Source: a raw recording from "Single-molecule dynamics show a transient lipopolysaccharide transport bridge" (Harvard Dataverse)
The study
The authors label one subunit at a time (LptA, B, C, D or E) of the machine that carries LPS from the inner to the outer membrane, and film single molecules in bacteria (inferred to be live Escherichia coli). Fast recordings are for tracking, slower ones for how long spots last; some sets add induced Lpt proteins or LpxC inhibition, with controls.

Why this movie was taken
It is one of several raw recordings of labelled LptB, the cytoplasmic ATPase of the inner-membrane complex, in untreated cells, made for spot lifetimes. Single-channel TIRF lights only the side of each cell next to the coverslip. Grey is labelled LptB (tag and dye unknown); cell outlines are not shown. No stimulus is recorded. 150 frames, 0.50 s apart, 0 to 74.8 s: the start of a 200 s recording. The view is a spot-rich 30.7 µm crop, 0.080 µm per pixel, smoothed, static background subtracted, fixed contrast (brightest objects saturate), with no bleach or drift correction. Spots are diffraction-limited and can vanish by bleaching, blinking or leaving the lit zone; some may be dye stuck to the glass. Brightness and spot counts cannot be compared between movies.

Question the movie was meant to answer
How long do individual LptB spots stay visible in one place in untreated cells, and how do they behave meanwhile?

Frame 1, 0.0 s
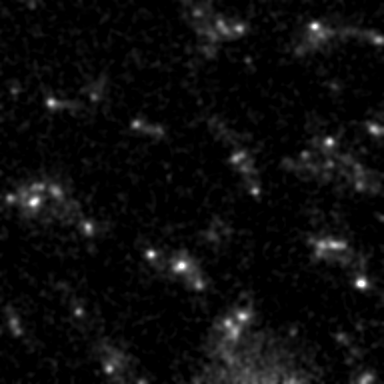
LptB is the ATPase that powers the LPS export machine of the bacterial envelope. From earlier work, two LptB copies sit on the cytoplasmic face of the inner membrane beneath LptF and LptG, and their ATP cycles drive LPS out of the membrane and onto LptC. LPS then passes along a periplasmic bridge of LptA to LptD-LptE, which inserts it into the outer surface. A complex joined to a bridge should be held nearly still, because outer-membrane proteins barely move, whereas an unbridged one should drift within the inner membrane. How long an LptB spot stays in place therefore probes how long that connection lasts, although bleaching sets an upper limit.

At the start, these untreated cells carry LptB both as compact spots and as fainter haze. Several spots, some in short rows, lie within hazy patches a few micrometres long, probably the lit undersides of single cells or small groups. The sharp spots are candidates for held complexes; the haze probably combines moving LptB, blurred during exposure, with out-of-focus signal. The brightest may hold several labelled copies, and isolated ones could be dye on the glass. One frame cannot show which are bridged, or for how long.

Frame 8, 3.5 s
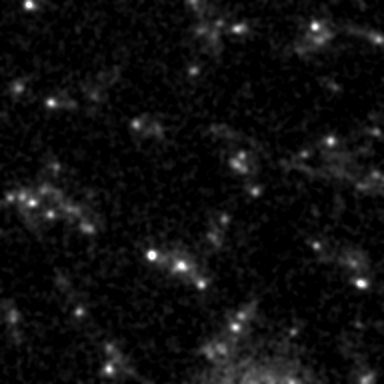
LptB is splitting into two behaviours: some molecules hold still while others roam the inner membrane. About a dozen compact spots, including the brightest ones, keep their places through all 3.5 s, as expected if those complexes are bridged to the outer membrane. Because they stay put, the motion elsewhere is not stage drift. Dye on the glass would also hold still, so position alone does not prove bridging.

In the patch just above the very bright spot at lower right, LptB forms a short row at first, scattered spots by 0.5 s, mainly one compact spot at 1.0 s and faint haze by 2.0 s. A spot then appears at the patch's far end and stays from 2.5 s. The large left-hand cluster also rearranges from frame to frame. This fits unbridged LptB complexes diffusing, with the late spot possibly one that was captured, though blinking or entry into the lit zone could look the same.

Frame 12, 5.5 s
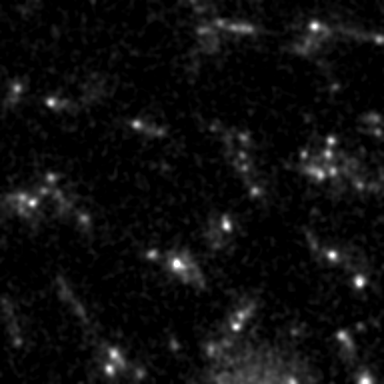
LptB's held spots are now ending: several vanish or dim while many neighbours stay put. The spot at the upper-left corner, which appeared about 1.5 s into the recording, is steady at 4.0 s and gone from 4.5 s onward. Such an abrupt loss fits either one dye bleaching or one complex leaving its bridge. The bright spot at one end of the lower-centre row, fixed since the start, instead falls by about a third at 5.5 s without moving, as if one of several labelled copies there had bleached, blinked or left.

Below the large left-hand cluster, a spot holds through 5.0 s, then only a faint streak about 4 µm long remains. That LptB probably came free and spread along its cell, although bleaching over existing haze would look similar.

The late spot I suggested might be captured held only about two seconds, fading by 4.5 s as another brightened about 1.5 µm away and stayed through 5.5 s. This could be one complex relocating or two molecules. At right, a hazy patch resolves into extra spots at 5.5 s, too recent to call bound.

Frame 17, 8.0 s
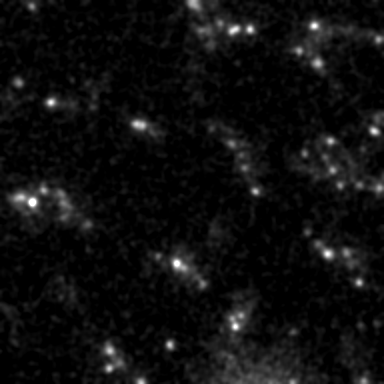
LptB shows a third behaviour here: brief pauses between roaming and long holding. In the bright-spotted cell at lower centre, a second spot appears at 6.0 s about 2.5 µm from the steady one, keeps its place, and is nearly faded by 8.0 s. In the upper-right patch, another spot appears at 6.5 s and is still there. These may be short-lived bridge attachments, or complexes that slowed for other reasons.

Of the extra spots in the right-hand cluster, only one clearly holds through 8.0 s, beside three that have been there since the start; the others shift or are lost within about a second, so that patch mixes held and mobile LptB. Below it, signal beside a persistent bright spot changes position almost every frame, fitting LptB diffusing past a held complex.

The bright spot above the lower-centre cell weakens over 5.5 to 7.0 s into haze. That suggests release more than one-step bleaching, though defocus is possible. The dimmed spot at the end of the lower-centre row weakens again at 6.0 s and is gone by 6.5 s. Loss in successive steps fits two or more labels bleaching in turn, which is plausible because each complex carries two LptB copies, but departure of the whole complex is also possible.

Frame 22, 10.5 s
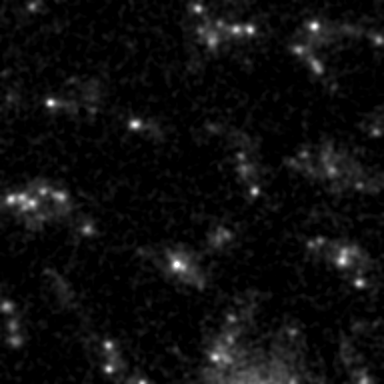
LptB keeps exchanging between held and mobile states, and sites gain and lose molecules. In the lower-left cell, the upper of two spots fades into haze at 8.5 to 9.0 s; from 9.5 s a bright spot stands about 0.4 µm away and keeps its place, while the lower spot never leaves. A short shift or a second complex arriving fits better than one dye blinking. The spot midway between the large left-hand cluster and the central row stays visible throughout, but is brighter around 7.0 to 7.5 s and again from 9.5 s. Extra LptB pausing beside it could explain this, as could a fluctuating dye.

In the lower-right cell, LptB's bright spot weakens at 8.5 s and is only haze by 9.0 s, and a new spot stands about 1.2 µm away at 10.5 s, while the cell's lowest spot never moves. That fits local release beside a stable attachment. The haze above the lower-centre cell also sharpens again, supporting mobile LptB there.

An isolated spot with no haze, near the bottom, vanishes between 8.5 and 9.0 s. It had already shown briefly near there at 5.5 to 6.0 s and disappeared before returning, so a blinking or shifting molecule fits better than one permanent bleaching step. Three spots at the lower-left edge are seen only at 10.5 s, too recent to call bound.

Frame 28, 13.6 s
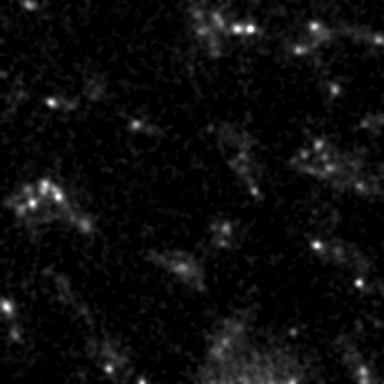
LptB loses one of its longest-held spots here as another settles. The bright one in the lower-centre cell, seen since the start, drops to haze between 12.0 and 12.6 s and does not recover. The haze along that cell persists, so mobile LptB remains. So abrupt a loss fits bleaching or release; the frames cannot separate them.

In the lower-right cell, the recent spot lasts only about a second. A bright spot then stands at that cell's other end from 12.0 s and holds to 13.6 s, within about 0.2 µm of where one paused at 2.5 to 4.0 s. Reuse of one site would suit a fixed outer-membrane partner, though a single coincidence is weak evidence. The cell's lowest spot still holds.

Elsewhere LptB keeps moving and pausing. The three lower-left-edge spots have gone by 11.0 s, so they were transient; a streak follows, and one spot holds near the uppermost site from 12.0 s. Beside the large left-hand cluster, an outlying spot disappears, then a streak linked to the cluster condenses into spots at 12.6 s, fitting LptB slowing towards one end of its cell. At upper right, an elongated spot disperses and another settles about 2 µm away from 12.6 s, possibly the same complex recaptured.

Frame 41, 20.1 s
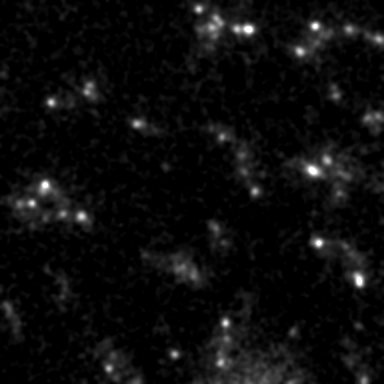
LptB appears to gather at a site it occupied only two seconds earlier, then leave it again. In the cell just below the right-hand cluster, the spot that settled at 12.0 s brightens from 14.1 s, stays strong through 18.1 s and falls back by 20.1 s, leaving a spot in almost the same place. Bleaching cannot explain the gain; extra labelled LptB pausing there could, as could a dark dye recovering. A mobile spot nearby shifts along the cell before fading. The opposite end, held since the start, weakens at 16.6 to 17.1 s, then from 17.6 s becomes brighter and elongated, probably two unresolved molecules. Transfer between the two ends is possible but not traced.

In the right-hand cluster, one held spot is lost by 18.1 s, while its neighbour holds from 17.1 s. A much brighter spot appears only at 20.1 s, too recent to call bound. The lower-left-edge spot ends by 15.6 s after about 3 s. The top pair and several other spots persist throughout, so holding times differ widely. The lower-centre cell has regained no steady spot.

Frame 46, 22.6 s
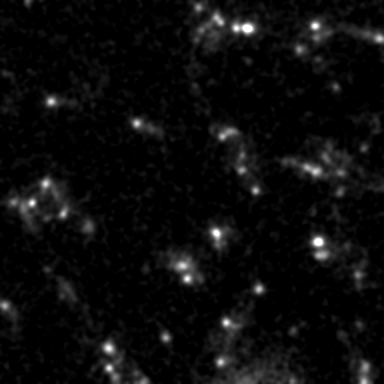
LptB crowds one end of a cell again. In the cell below the right-hand cluster, spots appear mid-cell at 20.6 s, a second spot sits about 1 µm from the long-held one at 21.6 s, and the held site is much brighter by 22.1 s. The opposite end splits into two spots at 22.1 s and is faint by 22.6 s, so that site held at least two LptB molecules or complexes. Because the gain came before most of that loss, simple end-to-end transfer cannot explain all of it. Repeated brightening here favours mobile LptB pausing, though dye recovery remains possible.

In the haze above the lower-centre cell, LptB condenses into a bright spot from 22.1 s, probably a complex slowing or newly captured. The lower-centre haze itself sharpens into two spots by 22.6 s, too recent to call bound.

In the right-hand cluster, the bright 20.1 s spot dims but stays until 22.1 s, then stretches into a streak, more like movement than bleaching. Its neighbour, held since 17.1 s, fades by 22.1 s. The top pair still holds.

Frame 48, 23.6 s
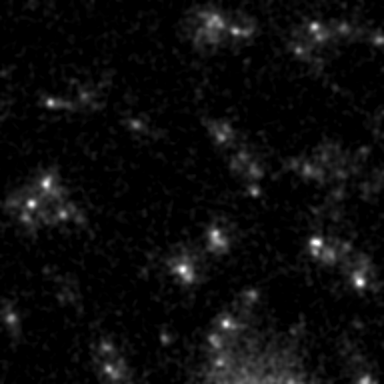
LptB shifts its balance within the cell below the right-hand cluster: the crowded end thins out as the opposite end refills. By 23.1 s the held spot has dimmed and a separate spot lies inward from it, which is haze by 23.6 s. At the far end, two close spots at 23.1 s become one bright spot. The ends are about 4.7 µm apart, probably too far for a membrane complex to diffuse in half a second, so local capture or dye recovery explains this better than direct transfer.

The brighter member of the top pair, in place since about 6 s, weakens at 23.1 s and is only a faint tail beside its partner by 23.6 s. That stepwise loss fits several labels bleaching or leaving.

In the lower-centre cell, one new spot persists for 1 s while the other weakens. LptB in the right-hand streak disperses into haze, consistent with its being mobile.

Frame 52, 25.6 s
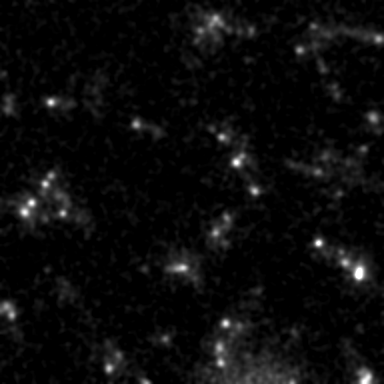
LptB keeps collecting at the end of the lower-right cell farther from the right-hand cluster. Spots appear mid-cell and beside that end from 24.1 s, and the end is much brighter by 25.1 s, while the opposite end shrinks to one compact spot. The bright centre also shifts about 0.7 µm inward, so this is several LptB molecules being rearranged, not one held complex. One mid-cell spot holds from 24.6 s but dims by 25.6 s, probably a brief pause.

In the central row, LptB settles between two steady neighbours from 24.6 s. In the right-hand cluster, a spot at 24.1 s smears, then re-forms about 0.9 µm away at 25.1 s, fitting diffusion between pauses.

The lower-centre spot, held since 22.6 s, stretches into a streak at 25.6 s, favouring release over bleaching. The top pair's remaining partner fades, while a dim spot at the brighter member's site persists, suggesting residual or newly arrived LptB.

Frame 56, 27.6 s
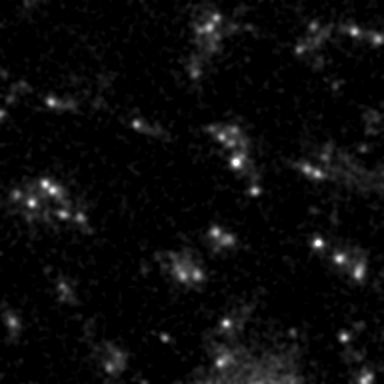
LptB now drains from the crowded end of the cell below the right-hand cluster. That end falls steadily from saturated at 25.6 s to a dim, elongated spot, while a mid-cell spot about 1.9 µm away brightens to a peak at 26.6 to 27.1 s, stays fixed, then dims. The opposite end barely changes. Some LptB may have moved inward and paused, though bleaching plus separate capture would look similar.

Just above the lower-centre cell, one LptB spot keeps its place while its neighbour shifts past it by roughly 0.8 to 1 µm per frame until 26.6 s. If it is one molecule, a mobile complex is passing a held one.

In the upper-right patch, a streak gives way to a spot that holds from 26.6 s, fitting slowing or capture. In the lower-centre cell the streak disperses, then two spots form by 27.6 s, strengthening the case for release. The left-hand cluster loses one bright spot by 26.6 s beside an unchanged neighbour, so single attachments or dyes end independently.

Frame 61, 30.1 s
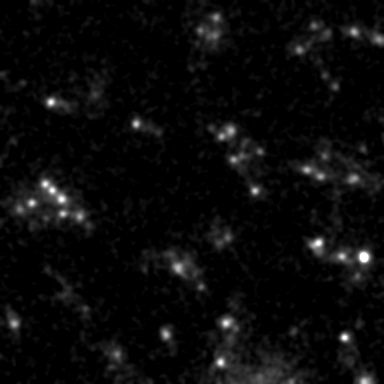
LptB in the cell below the right-hand cluster dims, then rises across the whole cell. The mid-cell spot is gone by 28.1 s and the far end is only haze, yet by 29.1 s spots have returned mid-cell and at both ends. The far end saturates, centred about 1.5 µm from its 27.6 s position. Bleaching cannot give such gains. Mobile LptB slowing there could, but the nearly simultaneous rise also fits molecules entering from the unlit side, or the cell settling closer to the glass, which weakens my emphasis on local capture.

In the lower-left cell, the lower spot, fixed since the start, has dimmed at 27.6 s and is gone by 28.1 s while haze persists nearby, so a hold of about 27 s ends by release or bleaching. Near the lower right, a bright isolated spot keeps its place throughout; with no cell haze around it, it could be dye on the glass.

Elsewhere, the brightest central-row spot drops at 28.6 s to a dim double spot, as if several LptB labels separated, left or bleached. In the right-hand cluster, haze condenses into a spot that holds from about 29.1 s, and another brightens in the left-hand cluster from 29.6 s, both possible captures. The held spot above the lower-centre cell fades to haze by 30.1 s after about 7.5 s. The lower-centre pair soon smears out, so those were brief pauses.

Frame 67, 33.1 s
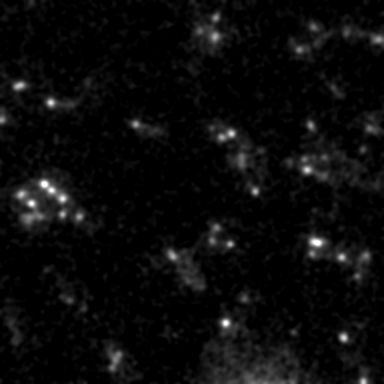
LptB redistributes between the ends of the cell below the right-hand cluster. The far end falls from saturated at 30.1 s, splits into two spots about 0.9 µm apart by 31.6 s and is faint by 33.1 s. The opposite end brightens by 30.6 s and stays bright, while the mid-cell spot keeps its place. These unequal changes argue against the whole cell settling or lifting evenly, though tilting remains possible; separate arrivals, departures and bleaching fit better.

Just above the lower-centre cell, LptB haze resolves at 31.1 s into about four spots within roughly 1 µm, leaving three dimmer ones by 33.1 s. Near-simultaneous capture is possible, but so is this cell's surface moving closer to the glass.

Other changes are local. At upper left, LptB brightens at a faint site and holds from 31.6 s, a possible capture. Near the bottom haze, a held spot vanishes between 32.1 and 32.6 s while its neighbour stays, fitting release or bleaching. Several left-hand-cluster and central-row spots persist throughout.

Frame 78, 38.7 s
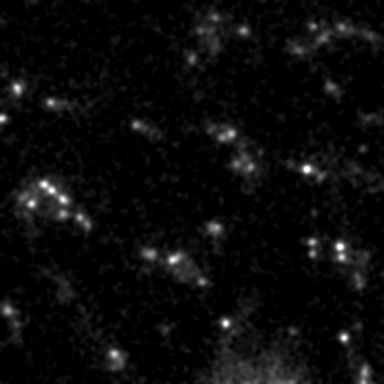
LptB in the cell below the right-hand cluster loses one of several neighbouring molecules or complexes. The end bright since 30.6 s resolves into two overlapping spots by 36.1 s. The one lost by 37.7 s sits where LptB has been visible since 12.0 s, so that site was occupied for about 25 s, perhaps by more than one molecule in turn. Its partner and a spot about 1 µm away remain, fitting individual bleaching or release. Beside the mid-cell spot, which keeps its place, another appears at 34.1 s, is bright from 34.6 s and stays, a possible capture; opposite changes within one cell again argue against uniform movement relative to the glass.

At the lower end of the central row, an LptB spot fixed since the start elongates inward at 36.6 s and is gone by 37.7 s, favouring release. The haze above it forms two spots by 38.7 s, but transfer is untraced.

Above the lower-centre cell, the three spots end unequally, leaving one that brightens and then broadens, so simple lifting does not explain their loss. In the right-hand cluster, one LptB spot holds as its neighbours fade. The left-hand cluster's diagonal row persists throughout.

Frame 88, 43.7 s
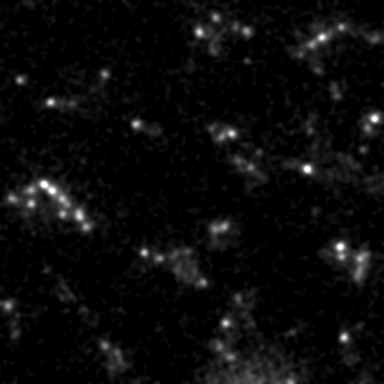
LptB in the cell below the right-hand cluster shifts ends again. The two spots at the previously bright end are lost in turn: one is only haze at 41.2 s while its neighbour still holds, then that one fades by 41.7 s and is gone by 42.2 s. The mid-cell pair holds its brightness. The opposite end gains spots from 39.7 to 40.2 s, before those losses, and they rearrange into an elongated patch. Losses half a second apart, and gains that come first, favour separate departures, bleaching and arrivals, although some tilt of the cell is not excluded.

In the lower-centre cell, LptB's bright spot peaks at 39.7 s and is only haze at 40.2 s, while the spot at its other end stays put. Either release or bleaching fits. At the lower-left edge, two compact spots stand out at 40.2 s; one lasts through 40.7 s and neither remains at 41.2 s, so both were momentary pauses.

A dim spot holds at upper left from about 40.7 s, a possible capture; another brightens at the right edge from 42.2 s. At the left-hand cluster's outer edge, a spot seen from about 40.2 s instead creeps outward by about 1 µm, so that LptB is moving rather than held. Most of the left-hand cluster's diagonal row persists, so long-held LptB coexists with this turnover.

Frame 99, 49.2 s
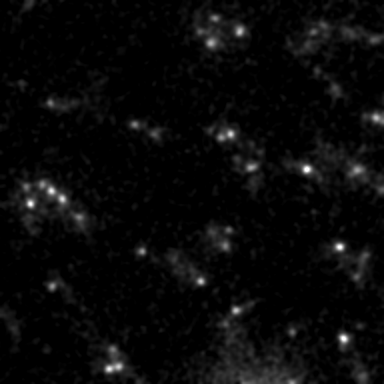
LptB loses several long-held spots here, and each ends on its own schedule. At upper left, a bright spot fixed since the start falls in steps from 48.7 s and is almost gone at 49.2 s, leaving the faint streak already beside it; about 48 s in place makes it one of the longest holds so far. In the cell below the right-hand cluster, one of the mid-cell pair weakens at 46.2 s and is gone by 46.7 s while its partner, under 1 µm away, stays bright. The lost spot is the older one, at that site since about 29 s, so it lasted about 17 s; tilting could hardly remove it alone, so release or bleaching fits.

The left-hand cluster's diagonal row also starts to break up. Its top spot dims by 47.2 s, and its lower end smears at 48.2 s and is weak by 49.2 s, hinting at release there, while neighbouring spots hold.

LptB is mobile elsewhere. The upper-right row dissolves into a streak by 44.7 s, then briefly re-forms spots. In the lower-left haze, one spot becomes two by 46.7 to 47.2 s and three by 49.2 s. One of them stands within about 0.1 µm of the site lost near 28 s, so LptB probably reoccupied it, though a dye recovering after a long dark period is possible. Above the bottom haze, a spot ends after 47.7 s when another, nearly 4 µm away, is already visible, so they are different molecules.

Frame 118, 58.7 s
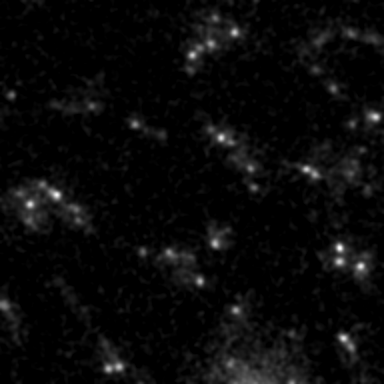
LptB joins and leaves sites beside molecules that stay fixed. In the cell below the right-hand cluster, the mid-cell spot holds throughout while other signal shifts nearby; at 57.2 s a row of extra spots appears beside it, leaving one about 1 µm away and another toward one end by 58.7 s. These may be mobile LptB pausing, too recent to call bound.

In the right-hand cluster, a held spot dims by 55.7 s as one appears about 0.8 µm away and stays. LptB may have split from a shared site, though bleaching plus separate capture fits too. The left-hand diagonal row blurs into a streak at 57.2 s, then one spot lies between two former positions, favouring renewed movement over bleaching alone.

The three lower-left spots I called possible captures diverge: one fades while two hold for about 10 s, strengthening the case for those two. Above the lower-centre cell, LptB only briefly condenses, splits and disperses, probably unbridged.

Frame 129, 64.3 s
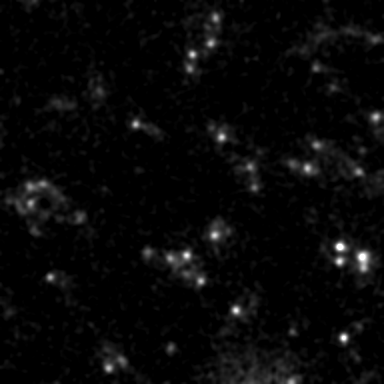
LptB in a dim cell just below the left-hand cluster goes from roaming to holding. A faint streak lies there at 58.7 s; one spot appears by 59.7 s and fades after about a second, while another, nearly 4 µm away, keeps its place from 60.7 s to 64.3 s as the streak shrinks. This fits a brief pause and a possible capture, with depletion of mobile LptB or bleaching thinning the rest.

In the left-hand cluster, the bright spot that settled on the diagonal row near 57 s holds to 61.2 s and is gone by 61.7 s, with a faint streak along the row afterwards, hinting at renewed movement. Another bright spot near the cluster's opposite edge stays only from 61.7 to 62.8 s, a pause. In the topmost group, one spot vanishes by 62.2 s beside unchanged neighbours, so release or bleaching is individual.

Below the right-hand cluster, the recent spot about 1 µm from the mid-cell one holds throughout, strengthening the case for capture, while LptB smears then brightens at the nearby end. The lower-centre cell alternates between haze and spots around one steady end spot.

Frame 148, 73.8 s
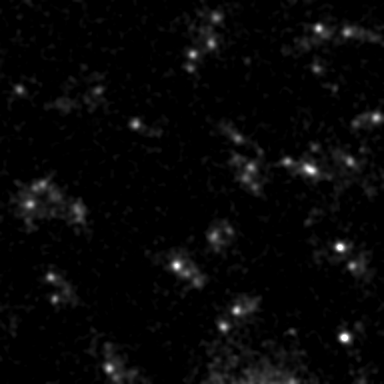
LptB swaps holding sites in several cells while a few positions stay occupied throughout. In the cell below the right-hand cluster, the spot about 1 µm from the mid-cell one has left its site by 65.8 s, and signal stands about 0.8 µm away, perhaps the same complex moving. The bright end empties between 67.3 and 69.3 s, as a spot settles slightly inward and holds to 73.8 s. The mid-cell spot, in place for almost 40 s, is unchanged.

In the central row, an LptB spot that had marked its site for about 50 s is lost between 70.3 and 70.8 s. Fainter signal about 1.3 µm along comes and goes through 73.8 s. Release followed by brief pauses could explain this, as could bleaching plus other mobile LptB.

The lower-centre cell has lost its clear end spot by 65.8 s and blurs to haze by 67.3 s. From 70.3 s LptB then holds within about 0.1 µm of where this cell's bright spot ended at 12.0 to 12.6 s, suggesting that a docking site is reused, although chance is possible. Beside the bottom haze, another spot joins a steady neighbour from 69.3 s.

Below the left-hand cluster, the possible capture has now lasted 13 s, strengthening that reading. In the bottom-left cell, a site occupied for about 24 s empties between 72.8 and 73.3 s beside its surviving neighbour, so holding times still vary molecule by molecule.

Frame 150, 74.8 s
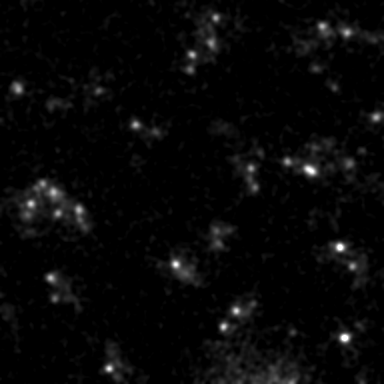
LptB is still exchanging between roaming and holding as this excerpt ends. In the left-hand cluster, LptB condenses around an unchanged bright spot: another spot appears about 1 µm away at 74.3 s and fades by 74.8 s, probably a pause. Three more sharpen from haze over the same second, too recent to call bound.

Elsewhere LptB disperses. At the upper end of the central row, an elongated streak and its spot leave only faint haze from 74.3 s. At the right edge, a dim spot goes while its brighter partner stays. Just above the lower-centre bottom haze, a spot pair remains fixed.

Over 75 s, spots lasted from under a second to tens of seconds, consistent with bridges of very unequal duration, though bleaching caps the longest times. Total signal has fallen by nearly half since the start, mostly in the haze, while the number of compact spots has fallen only about a tenth. Bleaching of the labelled pool explains this more simply than a change in LptB's behaviour. A lasting spot could also be a reoccupied site, several labels or dye on the glass.

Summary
LptB is the ATPase that drives LPS out of the inner membrane. From other work, the complex hands LPS to a periplasmic bridge reaching LptD-LptE (PMC8727689). Another inner-membrane protein, TolA, takes on the restricted mobility of outer-membrane proteins when tied to them (PMC5852019), so a bridged LptB complex should be nearly immobile. From 0 to 3.5 s, LptB already shows two behaviours: compact spots keep their places while other signal shifts or blurs into haze. Brief pauses of 1–3 s are clear from 6 s. Held LptB then ends spot by spot, as in the lower-centre cell at 12.0–12.6 s, the lower-left cell near 28 s and the upper-left cell near 49 s. In the cell below the right-hand cluster, LptB repeatedly brightens at one end or the other between 14.1 and 43.7 s, through arrivals and losses that I could not trace as end-to-end transfer. From 46 to 74.8 s, some long-held spots disappear beside unchanged neighbours and new ones settle, including one below the left-hand cluster that holds about 14 s to the end. Held and mobile LptB coexist throughout. Total signal falls by nearly half, mainly in the haze, while the number of compact spots falls only about a tenth; comparable untreated recordings fade too, so bleaching is the likely cause.

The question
This movie answers partly. LptB spots stay visible from under a second to tens of seconds, and meanwhile hold still, dim in steps, vanish abruptly or smear into streaks. When spots are linked automatically, about two-thirds of the tracks last under 2 s and about 4% last 16 s or more, although flickering haze inflates the short group. Long ones include the upper-left spot (0 to about 49 s), the mid-cell spot below the right-hand cluster (34.1 s to the end, about 40 s) and an isolated spot near the lower right (27.1 s to the end), which may be dye on the glass. The spot between the left-hand cluster and the central row, and one inside that cluster, are visible in every frame, though exchange at one site cannot be excluded. Bleaching, blinking, several labels, glass-bound dye and the excerpt's limits prevent a true bound lifetime. Nor does immobility alone prove bridging.

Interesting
1. LptB reoccupies sites. The lower spot in the bottom-left cell holds from 0 to about 27.6 s, its site is without a held spot for about 19 s, and LptB is back within about 0.1 µm from 46.7–47.2 s to the end. The lower-centre site lost at 12.0–12.6 s is held again from 70.3 s. Fixed outer-membrane partners could offer a reusable docking site. Confidence is moderate for return to the position and low for the cause, because a dye could recover. Two-colour imaging with LptD, plus a blinking control on fixed cells, would test this.

2. LptB held spots sometimes end as streaks, as in the lower-centre cell at 25.6 s and the lower end of the central row at 36.6 s. This suggests release into the membrane rather than bleaching. Confidence is low to moderate, because haze was often already present. Sparser labelling, with tracking at several laser powers and frame intervals, would separate the two.

3. LptB gathers unevenly at the ends of the cell below the right-hand cluster at 14.1–33.1 s and again near 40–44 s. It could reflect clustered docking sites or slower diffusion there. Unequal, one-by-one changes beside a steady mid-cell pair near 40–42 s argue against simple tilting as the whole cause. Confidence is low, since membrane curvature or partial tilting could contribute. A membrane dye with simultaneous LptB imaging would show cell position and poles.

